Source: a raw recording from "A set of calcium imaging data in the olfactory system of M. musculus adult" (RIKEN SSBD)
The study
The authors use in vivo two-photon GCaMP imaging of the adult mouse olfactory system (sensory neuron cell bodies, their axon terminals in glomeruli, and mitral/tufted cells) to compare activity during nasal airflow and during odors at several dilutions.

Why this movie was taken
It is one of a series of short scans of the dorsal olfactory bulb in a living, anesthetized mouse, recording ongoing activity of mitral/tufted cell dendrites in glomeruli with GCaMP3 (brighter when calcium rises). No odor is listed; sniff times and the exact airflow condition are unknown. Both panels show the same 509 x 64 µm strip, 0.66 µm per pixel. Top (gray): lightly smoothed fluorescence at fixed contrast. Bottom: dF/F against the mean of the whole movie, 5 µm blur: black no change, red +12%, yellow +32%, white +60% or more, blue -10%, cyan -20%. There are 120 frames, 0.069 s apart, from 0.0 to 8.2 s. Because the reference is the movie mean, not a resting baseline, blue means below average and steady activity looks black. Detector offset was not subtracted, and motion and bleaching were not corrected. Individual glomeruli are not labelled.

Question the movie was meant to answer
Without a listed odor, does the calcium signal in mitral/tufted cell dendrites change over time, and if so where and with what timing?

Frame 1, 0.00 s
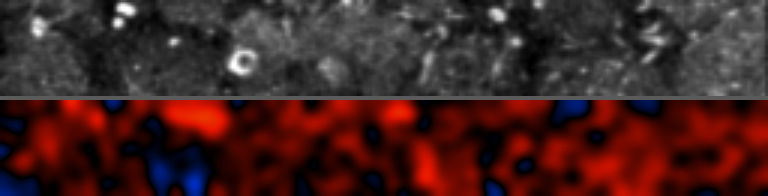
This strip crosses the glomerular layer of the dorsal olfactory bulb, where sensory axons carrying the same odorant receptor converge on the apical dendritic tufts of mitral and tufted cells. The hazy, rounded patches are probably glomeruli packed with GCaMP3-filled tufts, and the darker gaps are territory with little labelled dendrite. One bright ring, about 18 µm across with a dark centre, is probably a tufted cell body whose nucleus excludes the sensor; the small bright spots and short streaks may be other cells or dendrites cut by the optical plane.

Sensory axons release glutamate onto these tufts, and depolarization admits calcium through voltage-gated channels and NMDA receptors, while local interneurons restrain it. In other studies, airflow alone drives sensory neurons, partly through their mechanical sensitivity, so tufts can follow breathing without odor, at 2–4 breaths per second under anesthesia (PMC7378796). The movie asks whether such ongoing activity appears here, and in which glomeruli.

At this moment most of the neuropil sits modestly above its movie average, by about 2 to 5%, with a below-average area left of the ringed cell. The patch above and left of that cell stands highest, near 10%, so its tufts may already be active. Later bleaching would also make the first frame look high, and much of the fine mottling is probably single-frame noise.

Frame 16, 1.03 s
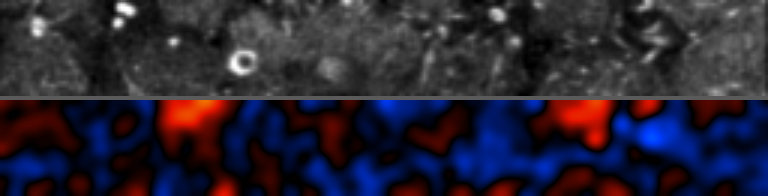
Tufts in the mottled patch beyond the dark gap are already cycling. Their calcium crests at 0.07, 0.41 and 0.76 s, by about 10, 8 and 6% above average, and falls below average between crests; the tufts between the small streaked processes and the gap cycle with them more weakly. A repeat every 0.34 s suits input on each breath. GCaMP3 relaxes with a half-time near 0.13 s at 37 °C in vitro (from PMC4630588), so it can follow such a rhythm in blunted form. Three cycles could also come from breathing movement, but the rounded patch just above does not swing with them.

Elsewhere the opening elevation fades to about the movie average by roughly 0.55–0.7 s, which fits clearance after input that began before recording, perhaps with focus drift.

Two patches about 40 µm wide now rise against this background. The one above and left of the ringed cell was near 10% until 0.28 s, flat by 0.7–0.8 s and is back near 10% from 0.96 s. The other, left of the bright streaks, has climbed to about 6% since 0.90 s. Each overlies a rounded neuropil patch, suggesting separate glomeruli receiving input.

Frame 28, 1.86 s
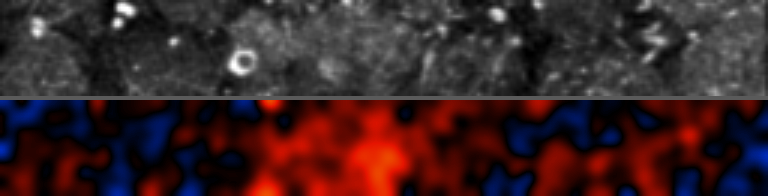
The mottled patch keeps time: its tufts crest again at 1.10, 1.45 and 1.79 s, making six evenly spaced calcium rises 0.34 s apart. Nearly three per second lies within the breathing range of anesthetized rodents (PMC7378796), so sensory axons probably excite this glomerulus on every breath. Slight breathing movement is the main alternative.

Other territories rise at different times. The far-left glomerulus jumps to about 10% above average at 1.17 s and declines gradually to near average by 1.8 s. A sharp rise followed by a decay over many frames fits one burst of input and calcium clearance.

Now a stretch about 100 µm wide, beyond the ringed cell, reaches roughly 8% above average, and up to about 15% past the hazy rounded body. It starts one frame after the latest crest in the mottled patch, as did weaker rises here at 1.17–1.24 and 1.52–1.58 s. Its tufts may therefore receive input slightly later in the same breath, with mitral and tufted cells of one glomerulus coupling together.

Of the two earlier patches, the one near the ringed cell faded by about 1.45 s. The one left of the bright streaks held 3–4% above average until then and was gone by 1.58 s.

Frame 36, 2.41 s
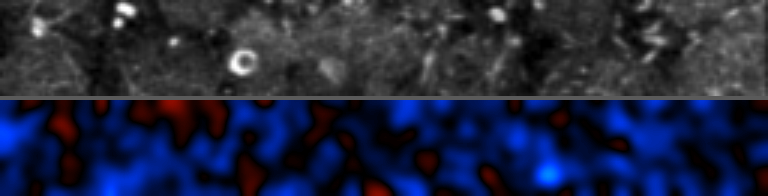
The tufts beyond the ringed cell complete a calcium rise and recovery. Their territory averages about 9% above the movie mean at 1.93 s, roughly halves by 2.00–2.07 s, stays weakly raised through 2.34 s, and is slightly below average now. That graded fall fits calcium clearance and GCaMP3 decay after a real burst of glomerular input. The next breath adds little here, with only a small bump at 2.20 s, so drive to this glomerulus varies from breath to breath.

The tufts on either side of the dark gap follow their own timing. They are about 5% below average at 2.00 s, just after the neighbouring territory peaks, crest together near 6–7% at 2.14–2.20 s, and are low again by 2.34 s. This is the next beat of their 0.35 s rhythm, and its offset from the tufts beyond the ringed cell suggests that different glomeruli fire at different phases of one breath.

Most of the strip is now about 2% below average, because the cycling tufts are in their trough while the burst next to them has worn off. That shared low needs no active inhibition.

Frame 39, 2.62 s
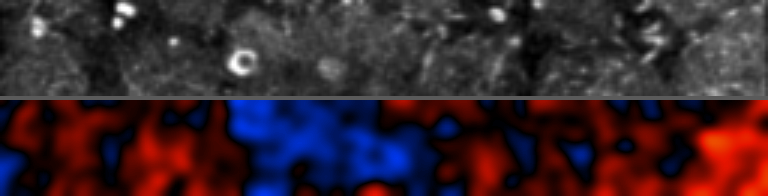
Calcium rises in separate tuft territories one after another within a single breath, while a neighbour stays low. The tufts between the small streaked processes and the bright streaks rise on their next beat, to about 8% above average in the mottled patch at 2.48–2.55 s and about 4% before the dark gap. As that signal starts to fall, the rounded glomerulus at the far right end jumps from average to about 8%, locally above 15%. Left of the ringed cell, the tufts rise by about 5% in the same frame.

This order, with the tufts around the gap first and the others one or two frames later, matches the earlier burst beyond the ringed cell, which also followed a crest in the mottled patch. It fits glomeruli that receive input at different phases of breathing, although receptor type, airway position or local circuits could each set the delay.

The tufts beyond the ringed cell, which burst near 1.93 s, skip this breath and stay about 4% below average, with a fairly sharp border at that cell. Such borders argue against a uniform focus shift. The far-right rise is only one frame old; a slow decay would support real input.

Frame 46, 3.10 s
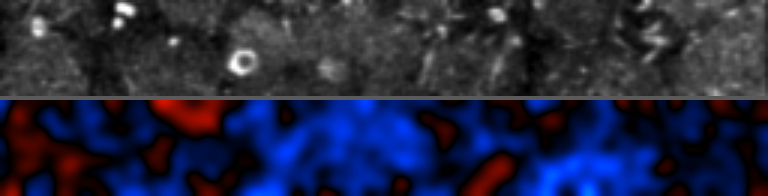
The tufts of the far-right glomerulus complete a calcium transient: they average 7 to 8% above the movie mean through 2.76 s, are down to half by about 2.82–2.89 s, and reach slightly below average by 3.10 s. This graded fall over roughly a third of a second fits calcium clearance and GCaMP3 decay, so the rise at 2.62 s was probably a real burst of sensory input.

The mottled patch beats on. It is about 7% below average at 2.76 s, 7% above at 2.89 s, and nearly 8% below now. Its bright spots and the dim neuropil between them rise and fall together, which fits a calcium change through the whole tuft better than fine processes slipping in and out of focus. Its signal can fall below average because the reference is the movie mean, not rest, and the fall of roughly a fifth of a second is within reach of GCaMP3.

The tufts beyond the ringed cell stay 4–5% low through both breaths. The patch above and left of that cell rises again from 2.96 s, to about 7%, suggesting renewed input about 2 s after its earlier rise.

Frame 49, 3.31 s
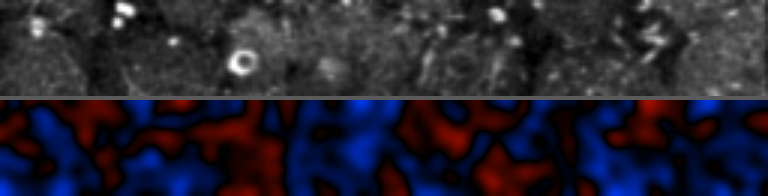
The tufts around the dark gap give only a weak beat on this breath. Calcium from the small streaked processes to the mottled patch rises together to roughly 2–4% above average at 3.17–3.24 s, then breaks up by 3.31 s. It arrives on time, about 0.35 s after the crest at 2.89 s, so the rhythm continues while its strength falls. Shallower breaths, less transmitter released by the sensory axons, or more local inhibition could each weaken it, and the frames cannot separate these.

The tufts beyond the ringed cell stay about 5% low through 3.24 s, then move back toward average, so their lull since about 2.4 s may be ending. Neuropil around the ringed cell turns slightly positive only in the last frame, too recently to call a response. The patch above and left of that cell has returned to about average since 3.10 s, so its apparent renewed input was brief and small.

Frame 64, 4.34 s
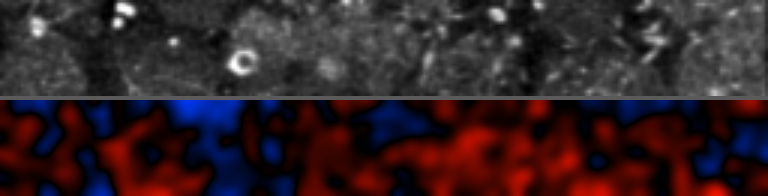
The tufts before the dark gap now receive their strongest breath-by-breath drive. Their calcium crests at 3.58, 3.93 and 4.27 s, at about 7, 10 and 8% above average, locally near 20%, and sinks almost to average between the first two. It is still about 5% up now. The mottled patch crests in the same frames, after a deep low near 9% below average at 3.45 s.

The tufts beyond the ringed cell answer just behind them. They jump to 7% at 3.65 s, decay smoothly to average by 3.86 s and rise again to about 5% at 4.00–4.07 s, ending the lull. Two bursts on successive breaths, each about 0.1 s after the tufts around the gap, explain this well; a small third rise follows now. The one-frame order suggests that the two sides respond at different phases of breathing. Their sharp border near the streaked processes fits separate glomeruli.

The far-left tufts rise to about 7% at 4.13 s and have already weakened. Left of the ringed cell, the tufts turn slightly positive in the last frame only.

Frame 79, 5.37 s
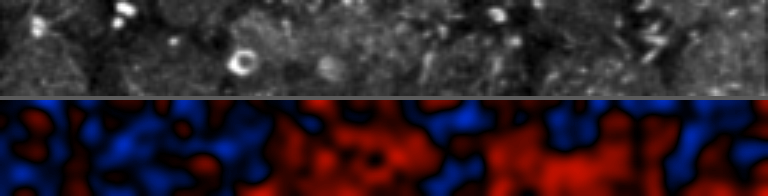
The tufts left of the ringed cell give their largest response so far. Their calcium climbs to about 12% above average at 4.48 s, locally 20%, and declines over several frames to near average by 4.69 s. That time course fits one burst of sensory input and GCaMP3 decay. The tufts across the ringed cell take no part, so the two sides probably belong to glomeruli driven at different times.

The tufts beyond the ringed cell are then recruited on three breaths: they reach about 5% at 4.75–4.82 s and again at 5.10 s, fall to average or slightly below in between, and are rising again now. The far-right glomerulus joins at 4.82 and 5.10 s, at about 4 and 5%. These dips are spaces between breaths rather than breaks in one held response.

The mottled patch keeps the beat, with crests at 4.62, 5.03 and 5.37 s and lows of about 7–8% below average between them. Its tufts lead and the other territories follow later in each cycle, which supports breathing-locked input with glomerulus-specific timing. The tufts before the gap are weaker than at 4.3 s.

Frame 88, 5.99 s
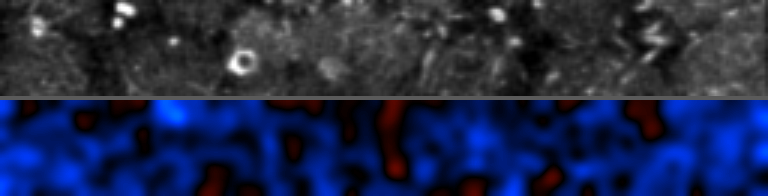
The tufts beyond the ringed cell follow two more breaths, more weakly each time. Their calcium crests at about 6% above average at 5.44 s, decays stepwise to average by 5.65 s, returns to about 3% at 5.79–5.86 s and fades by 5.93 s. Crests at 5.10, 5.44 and 5.79–5.86 s are about one breath apart, so sensory input probably drives each one. The far-right glomerulus joins the first, at about 4%, and the tufts left of the ringed cell join the second, at about 3%.

The tufts around the dark gap give only a weak beat at 5.65–5.72 s, then the mottled patch sinks to about 10% below average at 5.93 s, its lowest point so far. Weak input on this breath would let calcium fall further before the next rise.

Nearly the whole strip is now about 3% below average, including territories that were near average one frame earlier. Most territories are between beats, so waning activity could account for much of this; a small focus or brightness change may add to it, and active inhibition is not needed.

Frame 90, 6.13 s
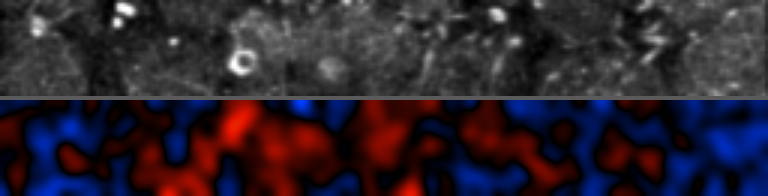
The next breath again reaches the glomeruli in order. The tufts from the small streaked processes to the bright streaks rise first, to about 3% above average at 6.06 s, mainly in the lower half of the strip. One frame later they are fading while tufts on both sides of the ringed cell rise, from about 1% below to 3% above average, with local spots near 10% just above the cell and in the neuropil to its lower left. The same lead and lag appeared on earlier breaths, so a shared breathing rhythm with different response phases explains this better than tissue simply returning to focus, which should lift both sides at once. One frame cannot tell whether either side of the ringed cell will sustain its rise.

The far-right glomerulus remains about 3% below average throughout and skips this breath, and much of the far left recovers only partly. A single brightness change therefore cannot explain the drop at 5.99 s; the far-right tufts may simply be in a lull, without any need for active inhibition.

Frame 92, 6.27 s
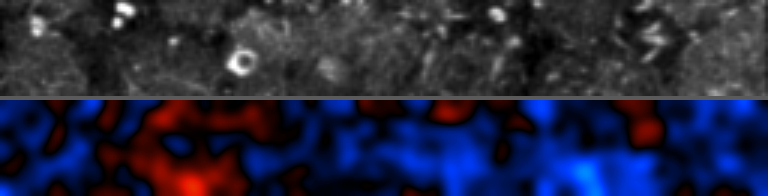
The tufts left of the ringed cell probably received real sensory input. Across roughly 90 µm, their calcium averages about 6% above the movie mean at 6.20 s and 4% now, with local spots above 10%, strongest low in the neuropil near a fine dendrite-like process. Holding for three frames while most of the strip falls below average fits glomerular drive with GCaMP3 decay, though a slight shift of that process through focus could add to the brightest spot.

The tufts beyond the ringed cell do not hold: their rise has already shrunk toward the cell at 6.20 s and is mostly slightly below average now. Both sides may have been excited on this breath, but only the left glomerulus strongly enough to leave a lasting signal.

The mottled patch goes from average to about 8% below within 0.14 s. This is the falling half of its beat, following its crest at 6.06 s, and such lows have come between crests throughout. The far-right glomerulus stays mostly in its lull.

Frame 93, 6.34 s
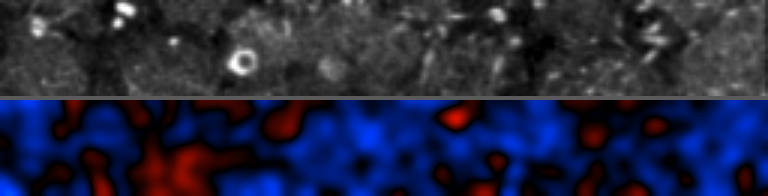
The tufts left of the ringed cell are past the peak of their response. Their calcium is still slightly raised, by about 2% on average, for a fourth frame, but the raised territory has shrunk to roughly 50 µm, and the hot spot low by the fine dendrite-like process has weakened. A partial fall, rather than an abrupt reversal, fits clearance after a burst of sensory input to one glomerulus, although losing the area just below the ringed cell in one frame suggests that noise shapes its edge.

The tufts beyond the ringed cell are about 4% below average, so the two sides now differ again. The far-right glomerulus also remains low. With so much of the strip below the movie mean, slow bleaching may add to a real lull.

The mottled patch climbs from about 8% below average to just under average in one frame, with small isolated spots leading. The timing, a little under 0.3 s after its last crest, fits the start of its next beat, though one frame of rise is only the beginning.

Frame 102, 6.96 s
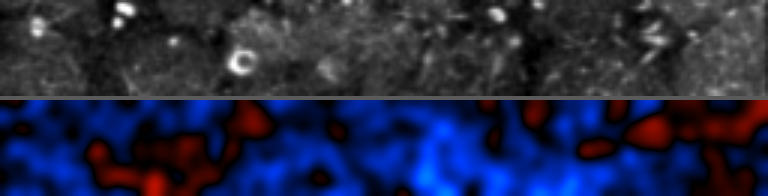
The mottled patch delivers one of its strongest beats. Its tufts reach about 10% above average at 6.41 s and 7% at 6.48 s, are 5% below by 6.61 s, crest again at about 4% at 6.75–6.82 s and sink to 6% below now. The crests are again about 0.34 s apart, so the falls are the spaces between breaths. The tufts before the dark gap no longer match it: they stay 3–8% below average apart from one small rise at 6.75 s. That split suggests that the two sides of the gap are separate glomeruli sharing a phase but receiving different amounts of drive.

The tufts left of the ringed cell finish their burst, declining to 2–3% below average by 6.62–6.68 s, which supports real input near 6.13 s. A weak signal low in the same territory, about 2% on average, appears at 6.89–6.96 s and could be renewed drive.

The tufts beyond the ringed cell reach average at 6.48 s and then sink to about 5% low. In the far-right glomerulus, the lull eases and its upper part is slightly up, but that rise is one frame old.

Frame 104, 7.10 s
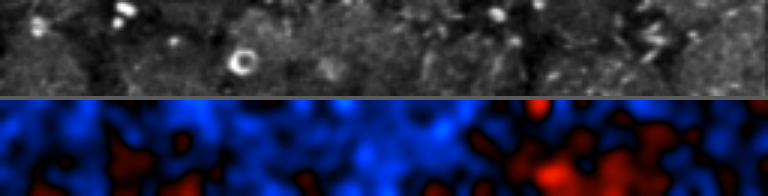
The mottled patch starts its next beat, rising from about 8% below average at 7.03 s to about 4% above now, roughly 0.35 s after its last crest. Its fine bright spots look stronger at the high point, and the dim neuropil between them brightens too. That pattern fits a calcium rise through the tuft at least as well as processes moving into focus, where spots would sharpen while their surroundings changed little.

The tufts left of the ringed cell do not sustain a second burst, so the renewed drive I suggested at 6.96 s now looks doubtful. Their raised calcium shrinks by 7.03 s to a small area low beside the cell, and only scattered weak patches remain now. The rise in the upper far-right glomerulus also fails to last: it retreats toward the bright streaks in one frame and is gone in the next.

The tufts beyond the ringed cell stay about 4–5% below average, consistent with continued low input, perhaps with some bleaching.

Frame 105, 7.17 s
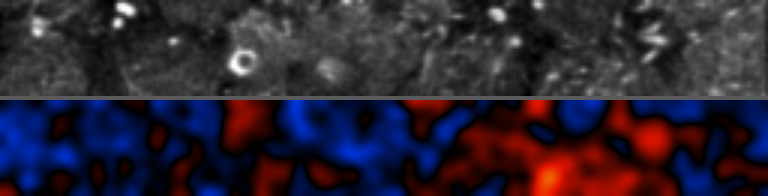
The tufts in the mottled patch complete another breath-paced rise: their signal strengthens for a second frame, to about 8% above average with one spot near 19%. The rise spreads to the tufts before the dark gap, which turn weakly positive after a long low stretch, and up toward the bright streaks. Earlier beats had the same two-frame climb and the same extent. The rounded patch immediately above the mottled one stays near its average, so the change follows a tuft territory rather than the tissue as a whole, favouring calcium over movement.

The tufts beyond the ringed cell move partway back toward average but stay about 2% low. Small patches above and to the lower right of that cell turn positive in this frame only, too recent to separate from noise. On earlier breaths, this territory answered about one frame after the mottled patch. The far-left tufts remain low, and the far-right glomerulus stays mixed around average.

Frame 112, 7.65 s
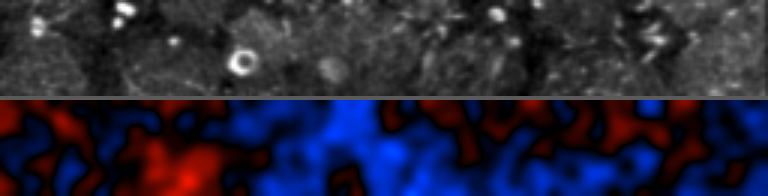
The tufts left of the ringed cell may be receiving another burst of sensory input. Their calcium is near or below average through 7.51 s, rises together to about 5% at 7.58 s and is still near 5% now, locally above 10%, strongest low in the same territory that responded at 6.13 s. Two frames of persistence and a repeated location fit renewed drive to one glomerulus. The rise begins one frame after the mottled patch crests at 7.51 s, as this territory's earlier bursts also began just behind a beat, so breathing probably times it even though only some breaths produce it.

The tufts beyond the ringed cell do not share this rise. A brief increase around that cell at 7.23 s, one frame after the previous mottled crest, shrinks by 7.30 s and is gone by 7.44 s; the territory then sinks to about 5% below average, consistent with low input.

The mottled patch falls to about 4% below average by 7.37 s, crests weakly near 4% at 7.51 s, and is about 4% below again now. The timing is regular, and the weaker crest again shows that drive varies between breaths.

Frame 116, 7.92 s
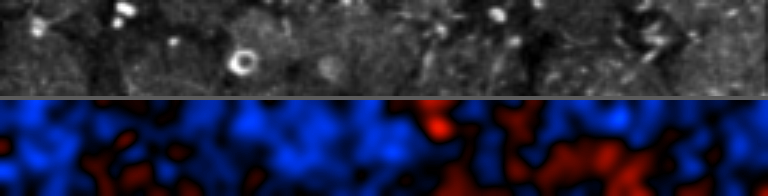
The tufts left of the ringed cell complete another brief response in this territory, after larger ones near 4.48 and 6.20 s. Their calcium is about 3% above average at 7.72 s, weakens and retreats toward the lower neuropil by 7.79 s, breaks into patches by 7.86 s and is mostly at or below average now. This graded fall over roughly 0.3 s fits calcium clearance and GCaMP3 decay, so sensory input to one glomerulus is likely. Weaker rises between these responses show that the glomerulus is driven unevenly, strongly on a few breaths and hardly at all on others.

The mottled patch climbs from about 7% below average at 7.72 s to nearly 9% above at 7.86 s, then partly fades. Its crest follows the one at 7.51 s by about 0.34 s, and the tufts before the dark gap rise with it. Its fine spots and the neighbouring oblique process brighten along with the neuropil around them, fitting another breath of input.

The tufts beyond the ringed cell stay about 5% low, and the far-left tufts sink by a similar amount, suggesting little input there, perhaps with some bleaching.

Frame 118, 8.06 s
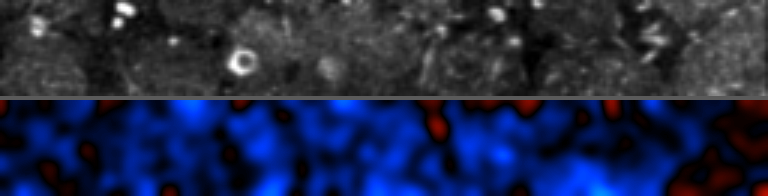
Most tufts are in a low-calcium state, with little sign of new sensory input. Neuropil on both sides of the ringed cell is roughly 3 to 5% below average now, and a small patch at that cell's left edge at 7.99 s is gone one frame later, too brief to call a response. The far-left tufts drift partway back toward average without a clear rise.

The far-right glomerulus is the exception: its lower part turns weakly positive, by about 2%, at 7.99 s and stays patchily raised now. This may be the start of modest input, but two frames cannot show it. Its departure from the rest argues against uniform bleaching or a brightness change as the whole explanation for the low state.

The mottled patch falls from about 3% above average at 7.92 s to 6% below now, the trough that has followed each crest. The persistence of this beat while most other territories are quiet indicates that breathing-paced input still reaches the bulb and that the quiet glomeruli are simply responding less.

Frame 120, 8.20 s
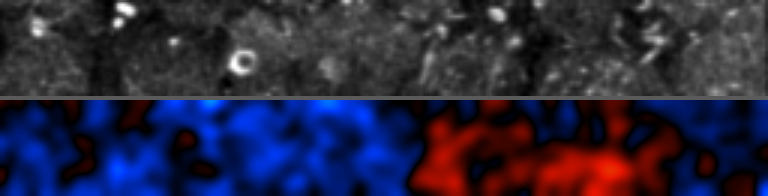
The mottled tufts end the recording on another crest, rising from about 6% below average at 8.06 s to about 8% above now, and the tufts before the dark gap rise with them to about 4%. This is roughly the twenty-fourth beat in 8.2 s, a steady 2.8 per second, within the breathing range of anesthetized rodents (PMC7378796). Calcium driven by each breath is the likeliest cause: the rhythm stops at the edges of tuft territories, the rounded patch just above lacks it, and bright spots and dim neuropil rise together. The tissue sways sideways with it by only about 0.1 µm, too little to produce the change, and a slightly larger sway at 4 per second leaves no matching brightness rhythm. Movement in depth cannot be wholly excluded without a respiration trace and a calcium-insensitive marker.

The far-right tufts fall back slightly below average, so the input I suggested at 8.06 s did not develop. The tufts beyond the ringed cell stay about 5% low, with a sharp border at the streaked processes. The recording therefore supports a breathing-paced calcium rhythm in some glomeruli, with larger, occasional bursts in others.

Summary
Olfactory sensory axons excite mitral and tufted cell tufts in glomeruli, and GCaMP3 reports the resulting calcium entry in blunted form. The tufts of the mottled patch rise and fall throughout the recording, about 24 times in 8.2 s, or 2.8 per second, by roughly 6% to either side of their mean. Tufts just before the dark gap keep the same time at about half the strength. Tufts beyond the ringed cell follow about 0.09 s later, and those left of it and at the far right about 0.11 s later, more weakly. The far-left tufts and the rounded patch above the mottled one show no such rhythm.

Larger bursts ride on this beat in other territories: far left at 1.17 s, beyond the ringed cell at 1.93 s, 3.65 s and on successive breaths from 4.8 to 5.9 s, far right at 2.62 s, and left of the ringed cell at 4.48, 6.20 and 7.58 s. They average about 5–12% and decay over several frames. Outside the mottled patch most neuropil ends a few percent lower, through reduced activity, bleaching or both.

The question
Yes. Without a listed odor, tuft calcium probably changes in two ways. Around the dark gap it cycles at 2.8 per second, within the breathing range of anesthetized rodents (PMC7378796). Elsewhere, stronger bursts come on only some breaths and mostly begin just after a mottled-patch crest. Of the frames shown again, 0.00 s has a widespread early elevation, 3.10 s a trough in the mottled patch with the tufts beyond the ringed cell low, and 6.13 s the later-phase tufts rising on both sides of that cell; 7.10 and 8.20 s catch the mottled patch on the way up and at a crest. Calcium is likelier than movement, because the rhythm stops at tuft borders, differs in phase between territories and brightens spots and dim neuropil together, while the sideways sway is only about 0.1 µm. Breathing itself was not recorded, so airflow, odor traces in the air and centrally generated rhythm cannot be distinguished.

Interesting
1. Tufts around the dark gap lead, and others follow by about 0.1 s, roughly a quarter to a third of a cycle. Glomeruli may respond at their own phase of each breath, as different receptors, airway positions or local circuits would allow. Confidence is high for the offset and moderate for its neural origin. A respiration trace with artificial airflow at set rates would test it, and naris closure should abolish it.

2. Bursts left of the ringed cell, near 4.48, 6.20 and 7.58 s, begin just after a beat yet skip most breaths. Input near threshold, or slow changes in network excitability, could select the breaths. Confidence is moderate for breath timing and low for its cause. Longer recordings, and imaging of the sensory axons alongside the tufts, would show whether the skipping begins in the nose or in the bulb.

3. The rounded patch above the mottled one lacks the rhythm although it lies beside the strongest example. Its receptor may be less sensitive to airflow, or its tufts less excitable. Confidence is moderate, because the patch is dim. Odor mapping, labelled sensory axons and a calcium-insensitive marker, to exclude movement in depth, would test it.

